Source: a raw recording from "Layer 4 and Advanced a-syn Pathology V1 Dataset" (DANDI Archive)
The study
Alpha-synuclein preformed fibrils, which seed Lewy-like aggregates, were injected into mouse primary visual cortex (V1). Neuronal calcium was then imaged in vivo, in layer 4 at 3-6 months after injection and, in other mice, at an advanced stage of pathology.

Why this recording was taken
It is one of many runs collected to follow V1 activity; nobody chose it for what it shows. Live Scnn1a-Cre:GCaMP8s mouse 1965, 3 months after injection; the file does not say whether it received fibrils or was a control. Two-photon imaging of GCaMP8s, targeted mainly to layer 4 excitatory neurons; it brightens when they fire and does not label aggregates. Left: fluorescence. Right: same field, rise above each pixel's 30th percentile in this clip, 0% (black) to +94% (white); fine speckle is noise, embossed edges are tissue motion. The run is labelled DG, read as drifting gratings; stimulus times are not stored. The clip covers 59.6 s of a longer run: 150 frames about 0.4 s apart, each averaging four raw frames (10 Hz), so faster changes are blurred. Frames were rigidly aligned and smoothed; bleaching was not corrected. Scale not recorded; the picture may be rotated or mirrored.

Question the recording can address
Which cells in this field change in brightness during the run, when, and are the changes shared between cells?

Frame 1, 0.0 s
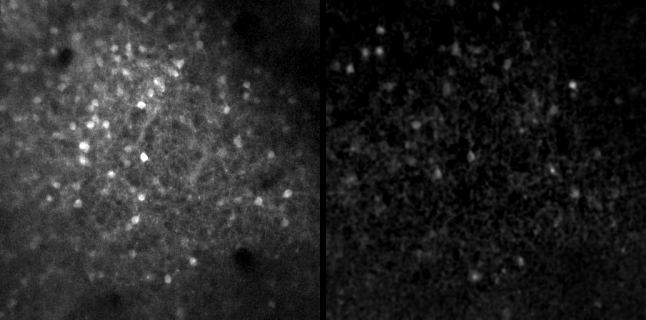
The field holds a network of neurons in mouse primary visual cortex, mostly layer 4 excitatory cells expressing GCaMP8s. In V1 generally, these cells receive visual input from the thalamus and pass it on within the cortex, many responding best to particular orientations or directions of motion. When a neuron fires, calcium enters through voltage-gated channels and binds the sensor, which brightens; pumps and buffers then clear the calcium. Scattered compact cell bodies sit in a diffuse haze, probably dendrites, axons and out-of-focus cells, while the rounded dark gaps are probably blood vessels. The run can show which neurons are recruited, and whether together, but not whether gratings drove them or whether alpha-synuclein pathology is present.

At this moment activity appears sparse: a minority of cell bodies stand modestly above their own baselines, including a small group near one edge of the field and a few isolated cells, while most of the tissue stays near baseline. Several of the clearest rises belong to cells that look dim in the raw fluorescence, whereas many bright cells show little change, so resting brightness probably reflects sensor expression, resting calcium or focus more than current firing. One frame cannot tell whether these elevated neurons are starting a response or recovering from one.

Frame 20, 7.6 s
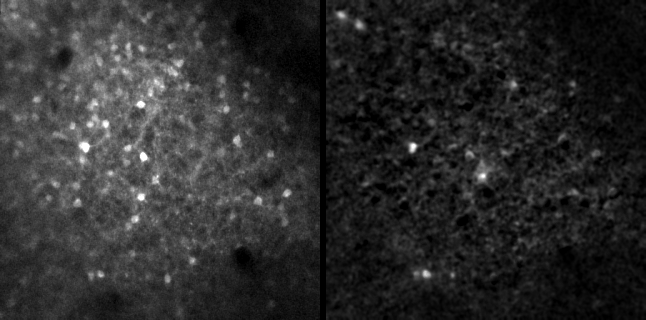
Activity passes between small sets of neurons rather than engaging the whole network. The group raised at the start sinks to baseline by 2.4-2.8 s together with the diffuse signal and returns with it by about 4 s, so its changes mostly follow the shared signal rather than marking one decaying burst. Meanwhile, one neuron brightens sharply at 3.6-4.0 s and dims over the next 2 s, and another, closer to the edge, switches on at 4.4 s, holds until 5.6 s and fades.

By 6.4 s an already bright cell rises strongly, together with a thin curved process, probably a dendrite carrying calcium from its spikes, and it stays high at 7.6 s. The process passes close to a second soma that brightens at 6.4-6.8 s and fades sooner, so two neighbours may be firing. A compact spot with a diffuse halo, perhaps a soma with nearby dendrites, strengthens alongside them. Two separate small clusters are newly raised by 6.8 s.

This staggered recruitment could reflect differently tuned cells responding to changing gratings, or spontaneous activity. The field-wide dip from 2.0 to 3.2 s comes while the tissue holds position, so quieter neuropil is likelier than movement.

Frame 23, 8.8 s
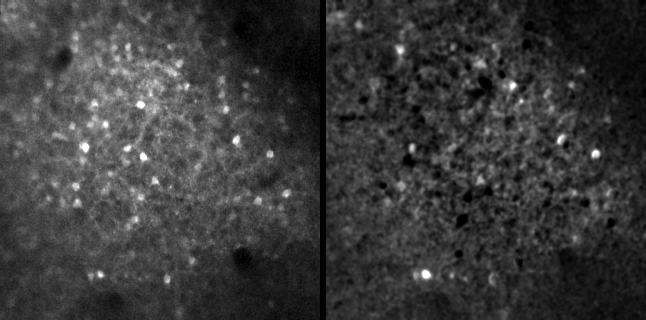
Tissue movement, probably a small shift in depth, now seems to explain much of the apparent change. From 8.0 s, several resting-bright cell bodies dim or vanish, leaving cell-sized dark spots in the rise map, while other cells appear nearby, one with a short process. Such abrupt, mixed losses and gains fit neurons leaving and entering the focal plane better than silencing and firing, and rigid alignment cannot correct depth. The earlier spot with a halo loses its shape by 8.0 s and a slightly displaced, triangular cell replaces it, so its response cannot be followed reliably.

Some activity still looks plausible. Of the two clusters raised at 7.6 s, the one near the edge beside the large vessel-like gap strengthens and stays high, while the other fades. Two already visible neurons on the opposite side brighten together at 8.8 s, perhaps through shared firing, though movement may contribute. The strongly raised cell with the process declines by 8.8 s, beside a dark motion edge.

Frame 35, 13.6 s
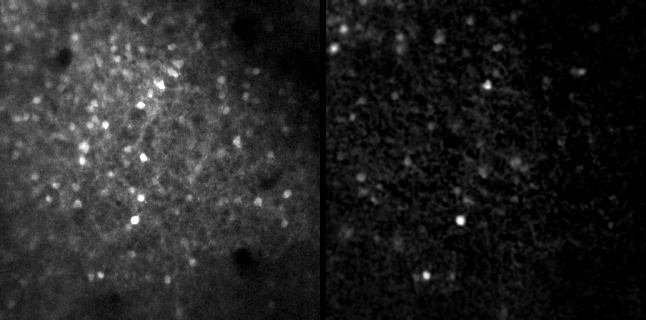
The imaged plane returns near its earlier depth, and a broad surge of activity follows. Cell-sized dark spots deepen through about 10 s, then largely disappear by 11.2 s as resting-bright somata reappear. The two neurons that brightened at 8.8 s follow the displacement and fall sharply on its return, so my suggestion of shared firing is weaker; focus could explain much of that pairing.

The diffuse signal then peaks at 11.2-11.6 s, when a cluster of somata in one corner flares together and a neuron on the nearby edge switches on. Shared input to these cells and to the surrounding dendrites and axons could explain this, although the plane has not fully settled.

The clearest single response comes next. One neuron, lost during the shift, is only modestly raised at 11.2-12.0 s, then brightens strongly at 12.4 s with an attached branching process, probably a dendrite filled with calcium during spiking. Its soma remains high at 13.6 s while the process fades. A neighbour peaks earlier, at 12.0 s, and an upper-central neuron switches on at 13.2 s, again suggesting staggered recruitment. The neuron beside the vessel-like gap dips near 10 s but is otherwise high.

The diffuse signal falls abruptly by 13.6 s with the plane nearly restored, so reduced neuropil activity is likelier than movement.

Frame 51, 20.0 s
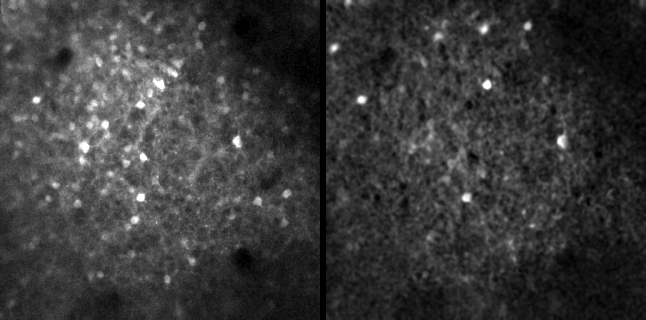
Activity turns over in this interval: the neurons active at 13.6 s wind down, and a different, partly overlapping group is recruited. The brightest neuron loses most of its rise by 16.8 s, fitting falling spiking and calcium clearance. A more peripheral neuron stays high until 16.8 s, then drops by 18.0 s, so the decays are not synchronized.

Recruitment is staggered too. One neuron near the field edge rises at 16.4 s and another by 18.0 s. At 18.8 s the upper-central neuron first seen at 13.2 s, only weakly raised since 14 s, jumps with fine processes attached, probably dendrites, and remains high at 20.0 s. Other somata climb between 18.8 and 20.0 s, including one on the flank with a short process, so several cells are now active together. This could be shared visual drive or a spontaneous network event.

The diffuse signal sits at its floor from 14.0 to 15.2 s, rises modestly near 16.4 s and is high at 20.0 s. Resting somata hold their places throughout, so neuropil activity explains this better than a focus shift, and the fading peripheral somata have probably just stopped firing.

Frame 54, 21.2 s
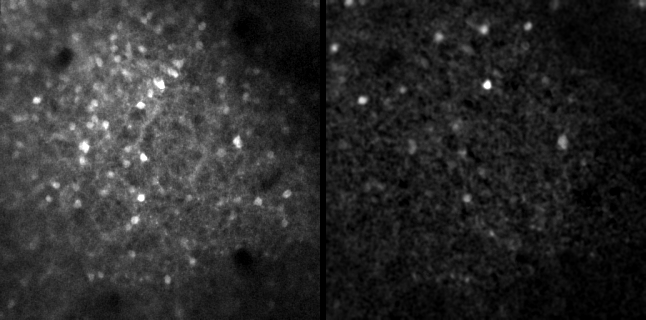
The co-active group is breaking up as its members wind down at different rates. One upper-central neuron stays at the top of the display range throughout, so it is probably still firing, although clipping could hide a decline. A neuron lower in the field fades steadily from 20.0 s. Another, toward the flank with a short process, holds its rise through 20.4 s, starts to dim at 20.8 s and falls clearly by 21.2 s, probably as spiking slows and calcium is cleared. Several peripheral somata also weaken but remain raised. One small neuron brightens briefly at 20.4 s, then subsides.

The diffuse signal peaks around 20.4 s and drops across much of the field by 21.2 s, while resting-bright somata largely keep their positions and shapes. That makes a large focus shift less likely and favours a brief wave of shared input or local activity in dendrites and axons, although a smaller movement or a global brightness change remains possible. The shared part of the activity therefore ends before its most active neuron does.

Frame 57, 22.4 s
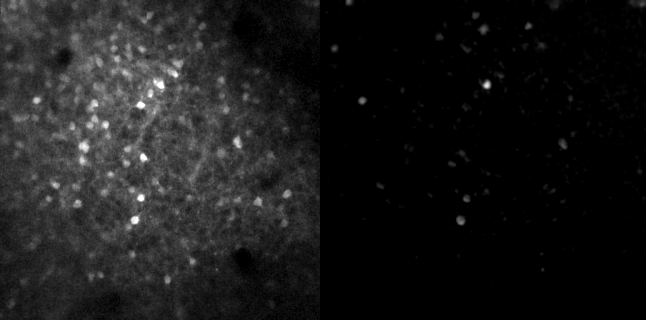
The shared activity ends, leaving only a few neurons clearly raised. The diffuse signal, still present at 21.6 s, falls sharply by 22.0 s and is almost gone at 22.4 s. Fading input to dendrites and axons is the likeliest cause: somata and tissue texture keep their places, which argues against a focus shift, and resting-bright somata change proportionally less than the tissue around them, which a uniform brightness change would not produce.

The upper-central neuron outlasts the drop, its rise only beginning to shrink at 22.4 s. The neuron toward the opposite flank and several peripheral somata dim more gradually, probably through calcium clearance, though loss of overlying haze would lower them too.

Against this decline, one already visible lower neuron, near baseline at 22.0 s, brightens at 22.4 s. It is the cell that fired with a branching process at 12.4 s. Its opposite direction argues for new firing rather than a field-wide effect, so this neuron is probably recruited a second time, about 10 s after the first.

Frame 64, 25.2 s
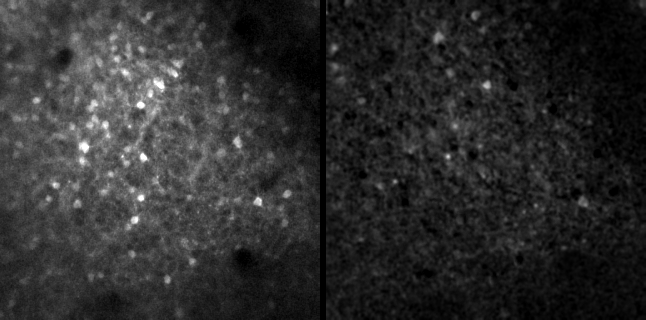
The network settles into a quiet spell, then a broad rise returns while the imaged plane holds. Through 24.0 s the remaining active neurons wind down without obvious replacements. The lower neuron that brightened at 22.4 s is already fading at 22.8 s, consistent with a brief burst followed by calcium clearance, while the upper-central neuron and one near the flank decay more slowly.

At 24.0 s a triangular neuron on the opposite flank begins to rise, and it peaks near 24.4 s as diffuse signal appears around it and on its side of the field. Its early start favours real firing, and the one-sided start of the haze fits local neuropil activity better than a uniform brightness change. The haze covers most of the field by 24.8 s and is stronger still at 25.2 s. Resting somata keep their positions and texture, quite unlike the displacement near 8 s, so the small new puncta at 25.2 s may be active processes or small cells, and movement is a weak explanation for the rise. In mouse V1, neuropil activity is known to fluctuate coherently over at least 200 µm, more so than the firing of the cells within it [PMC5519560]; a similar shared input could produce this rise.

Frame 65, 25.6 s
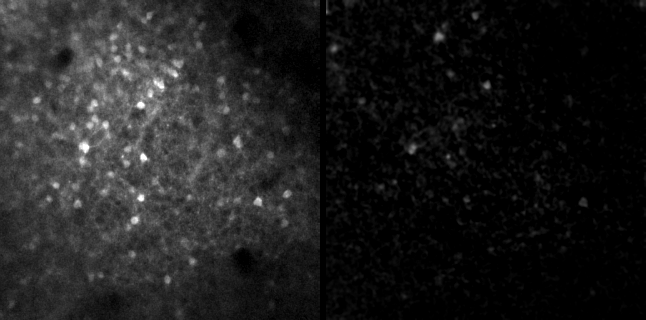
The broad rise collapses, leaving a few neurons raised. The diffuse signal drops to the map's baseline across nearly the whole field in 0.4 s, but the tissue itself dims by only about a tenth in that step, so this is a rapid decline rather than a complete loss. Somata hold their positions through it, so waning neuropil activity, which GCaMP8s reports quickly, is likelier than movement.

Against this drop, a resting-bright neuron on the flank, already rising at 25.2 s, stands out at 25.6 s with a faint process extending toward the centre. It is the cell that fired with a curved process at 6.4 s, and the process again leaves on the same side. That opposite change fits renewed firing with calcium in its dendrite. Two upper neurons stay raised, so they may be truly active, while the triangular neuron and a central punctum fade.

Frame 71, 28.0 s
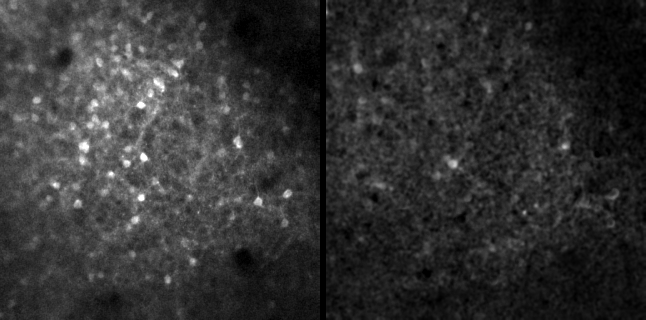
The network passes through a lull of about 1.5 s, then brightens broadly while the imaged plane stays put. From 26.0 to 27.2 s nearly the whole field sits at or below baseline while somata keep their places, so a focus shift is unlikely; quiet neuropil explains it best. The flank neuron loses its process by 26.0 s and its soma fades steadily, as expected if firing stops and calcium is cleared, which supports a real response. An upper neuron also fades, whereas the upper-central signal persists and becomes two-lobed, perhaps from two adjoining cells.

A weak rise at 27.6 s, including the triangular neuron, precedes diffuse brightening across most of the field at 28.0 s, about a third brighter within 0.8 s. A central neuron, previously dim beside a resting-bright one, then stands out most, jumping within one frame, and is probably firing. Some flank somata show bright rims and a process appears beside the triangular neuron, but the tissue texture matches that of the lull, so a broad return of input to dendrites and axons is likelier than displacement.

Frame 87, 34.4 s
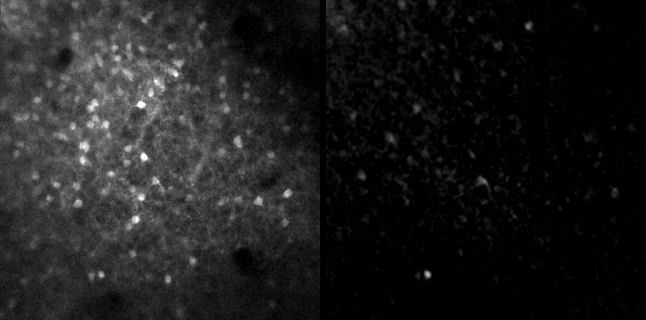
Neurons near the field's margins are recruited in turn while the broad rise builds and then collapses. By 29.2 s the central neuron from 28.0 s has lost its rise, and a small upper-edge neuron flares instead, staying high at 30.0 s and fading by 31.2 s. Two already visible lower neurons brighten together at 30.0 s and are much weaker at 31.2 s. Another lower neuron, beside the vessel-like gap and barely visible before, becomes strong by 30.8 s, stays high through 33.2 s and is dimmer but still raised at 34.4 s. It also appeared at 6.8 s, again as the plane began to shift, so focus may help reveal it, but it outlasts the displacement and is probably firing for a few seconds. This staggered order fits neurons with different inputs better than one synchronized event.

A moderate depth shift, about half that near 10 s, runs from about 29.6 to 33.6 s. The upper-edge flare precedes it and is the safer response; the others overlap it. Diffuse signal peaks near 31.2 s and then drops by 32.4 s with embossed motion edges, so neuropil activity and displacement remain entangled here. At 34.4 s, with the plane restored, a central neuron also raised at 30.0 s shows a curved process, perhaps a calcium-filled dendrite, against the field-wide fall.

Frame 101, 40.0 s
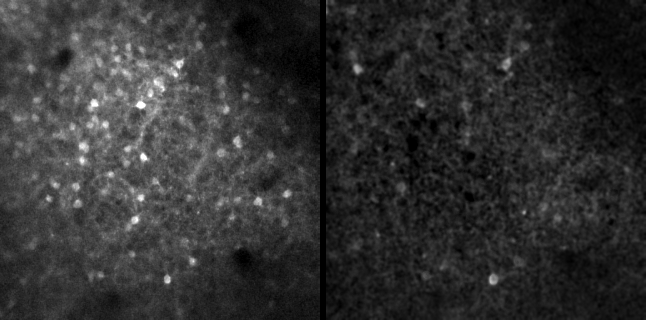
One neuron near the field's flank gives the cleanest response of this stretch, firing while the tissue around it rises and falls independently. It is the resting-bright cell that fired near 5 s. It stands out by 35.6 s while the field is at its floor, holds a rise of about a quarter through 37.2 s and is still raised at 38.0 s after the diffuse signal has gone. By 39.2 s it is weak, and by 40.0 s it no longer stands out. Its soma stays in place, so spiking for a few seconds followed by calcium clearance is likely. The upper-central neuron peaks at 36.4 s and fades by 37.2 s.

The lower neuron and the central cell with a curved process, both active at 34.4 s, have lost most of their rise by 35.2 s. The diffuse signal rises by 36.4 s and collapses by 38.0 s while somata stay put, so neuropil activity fits better than a focus shift.

At 40.0 s, about 4 s after the last rise, it returns unevenly, and a different lower neuron, an upper one and one near the opposite edge stand out. Some resting-bright somata look dark against it, but the tissue texture is unchanged, so these rises are probably firing rather than displacement.

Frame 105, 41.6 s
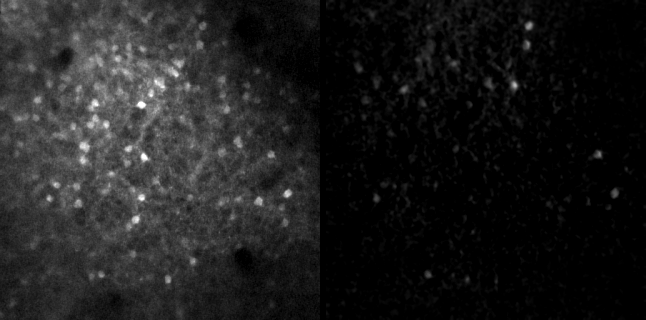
Recruitment passes from the neurons active at 40.0 s to a new set, while the diffuse signal drains away. At 40.4 s an upper neuron beside an already raised one brightens together with long, branching processes, probably dendrites filling with calcium. The processes dim within about 0.4 s and are mostly gone by 41.6 s, but the soma strengthens at 40.8 s and stays raised. Thin dendrites have little volume, so their calcium can rise and clear faster than the soma's; the imaged plane holds steady, so a focus shift is an unlikely cause.

The resting-bright flank neuron that fired near 36 s jumps again at 40.4 s, peaks at 40.8 s and then declines in place, fitting a burst and clearance. A neighbour of it emerges only by 41.2 s, as the first cell is already falling, which fits separate firing; both are still raised at 41.6 s. Two upper-edge neurons also remain raised, whereas the lower neuron from 40.0 s is nearly lost by 41.2 s.

The haze recedes first on the flank and last in the upper field, which fits fading neuropil activity better than a uniform brightness change.

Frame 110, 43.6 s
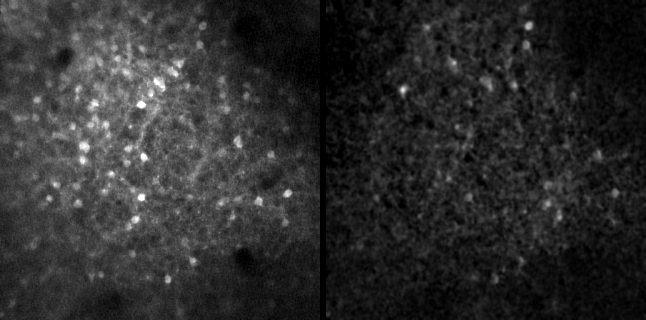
The network passes through a quiet second, then several neurons brighten as broad signal returns. The diffuse signal is nearly gone by 42.0 s and stays at the map's floor through 42.8 s while somata hold their places, so quieter neuropil is likelier than a focus shift. The upper neuron that had shown dendrites fades gradually, as expected from calcium clearance. The resting-bright flank neuron that jumped at 40.4 s outlasts the others through 42.8 s, whereas the neighbour that emerged at 41.2 s is almost gone by 42.0 s. The two therefore decay at different rates, and the longer signal suggests that the flank neuron keeps firing at a low rate.

At 43.2 s weak signal reappears, and it covers most of the field by 43.6 s, a little under 4 s after the previous rise. One neuron toward the opposite flank rises sharply, alongside a small lower cluster, an upper cell and the upper-edge neuron, perhaps through shared input. Resting somata keep their texture, so displacement is an unlikely cause of these rises.

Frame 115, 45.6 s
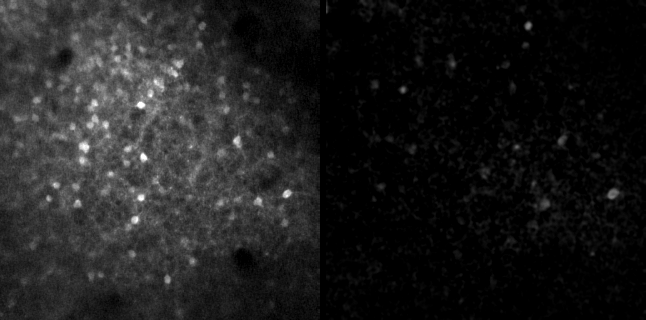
Activity turns over among a few neurons, and the most convincing new response starts as the broad signal collapses. The cell that rose sharply at 43.6 s stays high at 44.0 s and then fades over about 1.5 s in place, consistent with a short burst and calcium clearance. In the lower cluster, neighbours fade after 44.0 s while one soma peaks near 44.4 s and lingers, so its members do not share one time course.

A resting-bright neuron between this cluster and the upper field rises at 44.4 s. It is the flank neuron that was active near 20 s. By 44.8 s a thin process ending in a bright spot joins its soma, probably a calcium-filled dendrite; the process fades first and the soma dims more slowly.

The diffuse signal peaks near 44.4 s, making this the third surge in a row about 4 s apart, then falls from 45.2 s and is almost gone at 45.6 s with somata still in place. A regular external drive, such as a repeating stimulus, could pace such surges. Against the drop, the resting-bright edge neuron that fired near 36 and 40.8 s brightens again, probably from its own spiking, while the upper-edge neuron persists.

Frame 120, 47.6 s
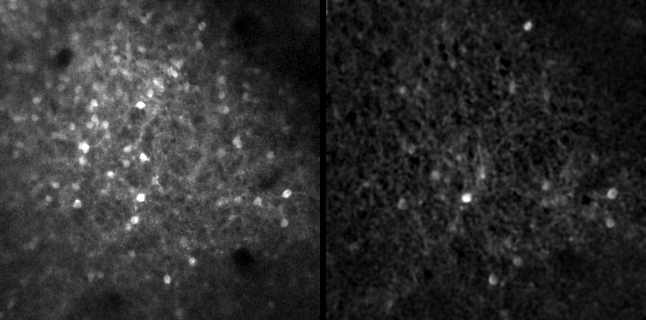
The network falls quiet, then broad signal returns and one neuron fires strongly within it. Through 46.8 s the edge neuron from 45.6 s fades in place, as expected when spiking slows and calcium is cleared, and the diffuse signal reaches the map's floor. The upper-edge neuron stays raised throughout, weakening and then recovering, so it may be firing repeatedly.

At 47.2 s the haze reappears together with a rise in a peripheral lower neuron, and by 47.6 s the edge neuron and its neighbour are raised too. The standout is a resting-bright, lower-central neuron, active near 20 s, that had only a small, brief rise at 46.4 s. It jumps between 47.2 and 47.6 s, far more than its surroundings, so a burst of spikes is likely. Fine streaks nearby may be calcium-filled dendrites, but their link to this soma is unclear.

A few other resting-bright somata look dark against the haze, but the tissue shows little sign of a depth shift yet, so movement probably adds little to the weaker rises.

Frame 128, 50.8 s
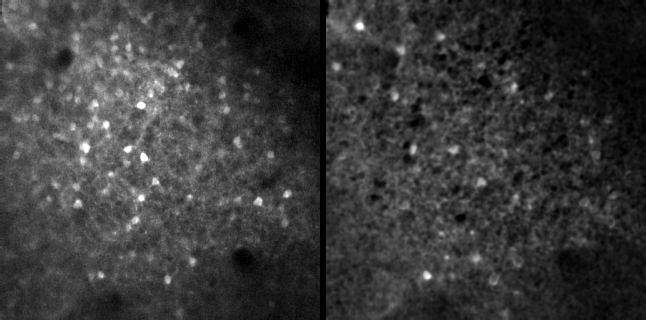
Two neurons fire strongly in overlapping but offset bursts, then a tissue shift obscures what follows. The lower-central neuron is still high at 48.0 s, strengthens again by 48.8 s and falls through 49.6 s. The edge neuron that responded at 45.6 s climbs from 48.0 s, peaks near 48.8 s with thin processes on either side of its soma, probably calcium-filled dendrites, and stays high at 49.2 s after the processes fade. Both are near baseline by 50.4 s. Their early rises precede the strongest signs of displacement, so repeated spiking followed by calcium clearance is likely, although the shift may hasten their apparent decay. The upper-edge neuron also fades by 49.6 s.

From 49.2 s cell-sized dark spots multiply, and the diffuse signal drops at 49.6 s. Somata emerging in the central and lower field are therefore uncertain responses. By 50.8 s haze returns and a corner neuron, faint at 50.4 s, flares with a thin process nearby; it may be firing, but movement could contribute.

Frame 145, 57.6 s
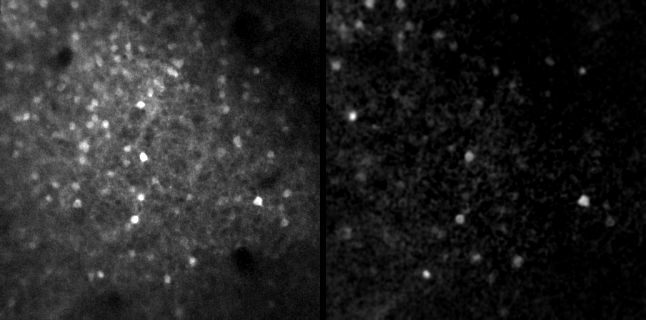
Several neurons appear to fire in turn while the tissue is displaced for about 6 s, and only a few remain raised once the earlier plane returns. A resting-bright lower-flank neuron brightens strongly at 51.6 s and one on the opposite flank at 52.0 s, each beside a thin process, probably a dendrite filling with calcium. The first is still raised at 53.2 s, whereas the second has lost most of its rise by then, so onsets and decays both differ. Lower-margin neurons peak together near 56.4 s, perhaps through shared input.

Other rises follow focus. The two flank neurons that brightened during the shift near 10 s brighten together again at 54.4 s, and the corner neuron from 50.8 s, high through 55.2 s, was also raised during that earlier shift. Cell-sized dark spots persist through 56.4 s, then vanish by 57.6 s as the haze collapses. A triangular central soma and a neighbour disappear or dim then, so focus probably explains much of their earlier rise.

Against that collapse, the opposite-flank neuron rises again and an edge neuron, raised since 56.4 s, stays high. Both are probably spiking, although refocusing could contribute.

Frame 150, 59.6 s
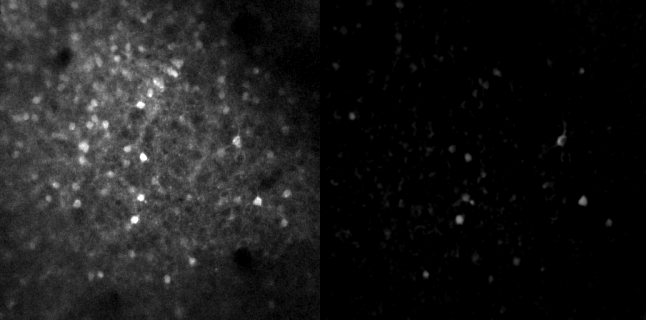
The network ends the clip quiet, with individual neurons firing against a silent background. Diffuse signal falls to the map's floor by 58.0 s and stays there through 59.2 s while somata hold position. The opposite-flank and edge neurons from 57.6 s dim smoothly in place, which favours calcium clearance after spiking over refocusing.

A resting-bright lower neuron, the one that fired with a branching process at 12.4 s and again at 22.4 s, rises at 58.0 s with a thin process reaching toward its neighbour, probably the same dendrite filling again. The process is nearly gone by 58.4 s, whereas the soma declines slowly through 59.6 s. At 59.6 s the flank neuron active near 20 and 44.8 s switches on within one frame, its soma and fine branches becoming visible together; a burst of spikes is likely. The lower neuron's neighbour, which burst at 47.6 s, also rises weakly beside a small bright spot.

Overall, the most convincing responses are staggered and cell-specific, and several cells fire repeatedly. The broad surges instead recur at roughly 4 s intervals through the second half of the clip, whether or not the tissue moves. That rhythm suggests a repeating visual drive, although stimulus times are needed to confirm it.

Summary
In this V1 field, neurons fire in brief, staggered bursts within a fluctuating diffuse signal, probably from dendrites, axons and out-of-focus cells. GCaMP8s brightens as spiking lets calcium in and dims as calcium is cleared. Small sets of cells were recruited in turn early on (0-7.6 s), until an apparent depth shift obscured them (about 8-10.4 s). A broad surge followed at 11.6 s, and one neuron fired with its process at 12.4 s. Several cells were raised together at 18.8-20.4 s, then decayed at different rates as the haze collapsed by 22.4 s. Broad rises and quiet spells then alternated, mostly with the plane steady, apart from a moderate shift at about 29.6-33.6 s. Individual cells kept responding: an edge neuron at 35-38, 40.4 and 45.6 s, an upper neuron with branching processes at 40.4 s, and two neurons in overlapping bursts at 47.6-49.6 s. Displacement returned from 49.2 s until about 57 s. The clip ends quiet, with a few neurons active, one newly bright at 59.6 s.

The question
The movie answers much of this. Which cells change, and when, is clear for some: the upper-central neuron outlasts its surroundings (21.2 s), the edge neuron brightens as the haze falls (45.6 s), and a flank neuron and its branches light up against a silent background (59.6 s). Most convincing somatic responses are staggered, with limited overlap, as at 20.0 and 48.8 s. What is shared is the diffuse signal, which rises and falls across nearly the whole field with a cycle of about 4.0 s, clearest from 36 s on. Its swings at 24-28 and 36-44 s occur without any evident depth shift, and bright somata change proportionally less than the tissue around them, so neither movement nor a uniform brightness change explains it alone. Two other runs from this mouse share the cycle, at nearly the same phase counted from the start of the run; a run from another mouse does not. That points to a repeating stimulus driving neuropil, though without stimulus times it is not proven, and no response can be assigned to a particular grating or to any effect of fibrils.

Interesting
Processes often dim before their somata (13.6, 41.6, 45.6, 58.4 s). This probably reflects faster calcium clearance in thin dendrites; I am moderately confident, and more so where the plane was steady (41.6 s). Full-rate, multi-plane imaging with a calcium-independent structural marker would test it.

Some neurons are recruited repeatedly. The edge neuron responds near 5, 36, 40.8, 45.6 and 48.8 s, the lower neuron at 12.4, 22.4 and 58.0 s with a process visible on the first and last occasions, and the flank neuron near 20, 44.8 and 59.6 s. The gaps are irregular, so a cell may respond only when its preferred stimulus comes round within the 4 s cycle, or may fire spontaneously. I am confident of the recurrence, but not of its cause. Stimulus timestamps and many repeats, compared with blank-screen activity, would separate these.

The large depth shifts (8-10.4 and 49-57 s) light up the same pair of flank neurons each time, so those rises probably reflect focus more than firing. Running can shift the imaged plane in V1 and also raise activity there [PMC7318612], so the mouse may have moved then; my confidence is low. Recording running and pupil size, alongside a calcium-independent reference channel, would test this.

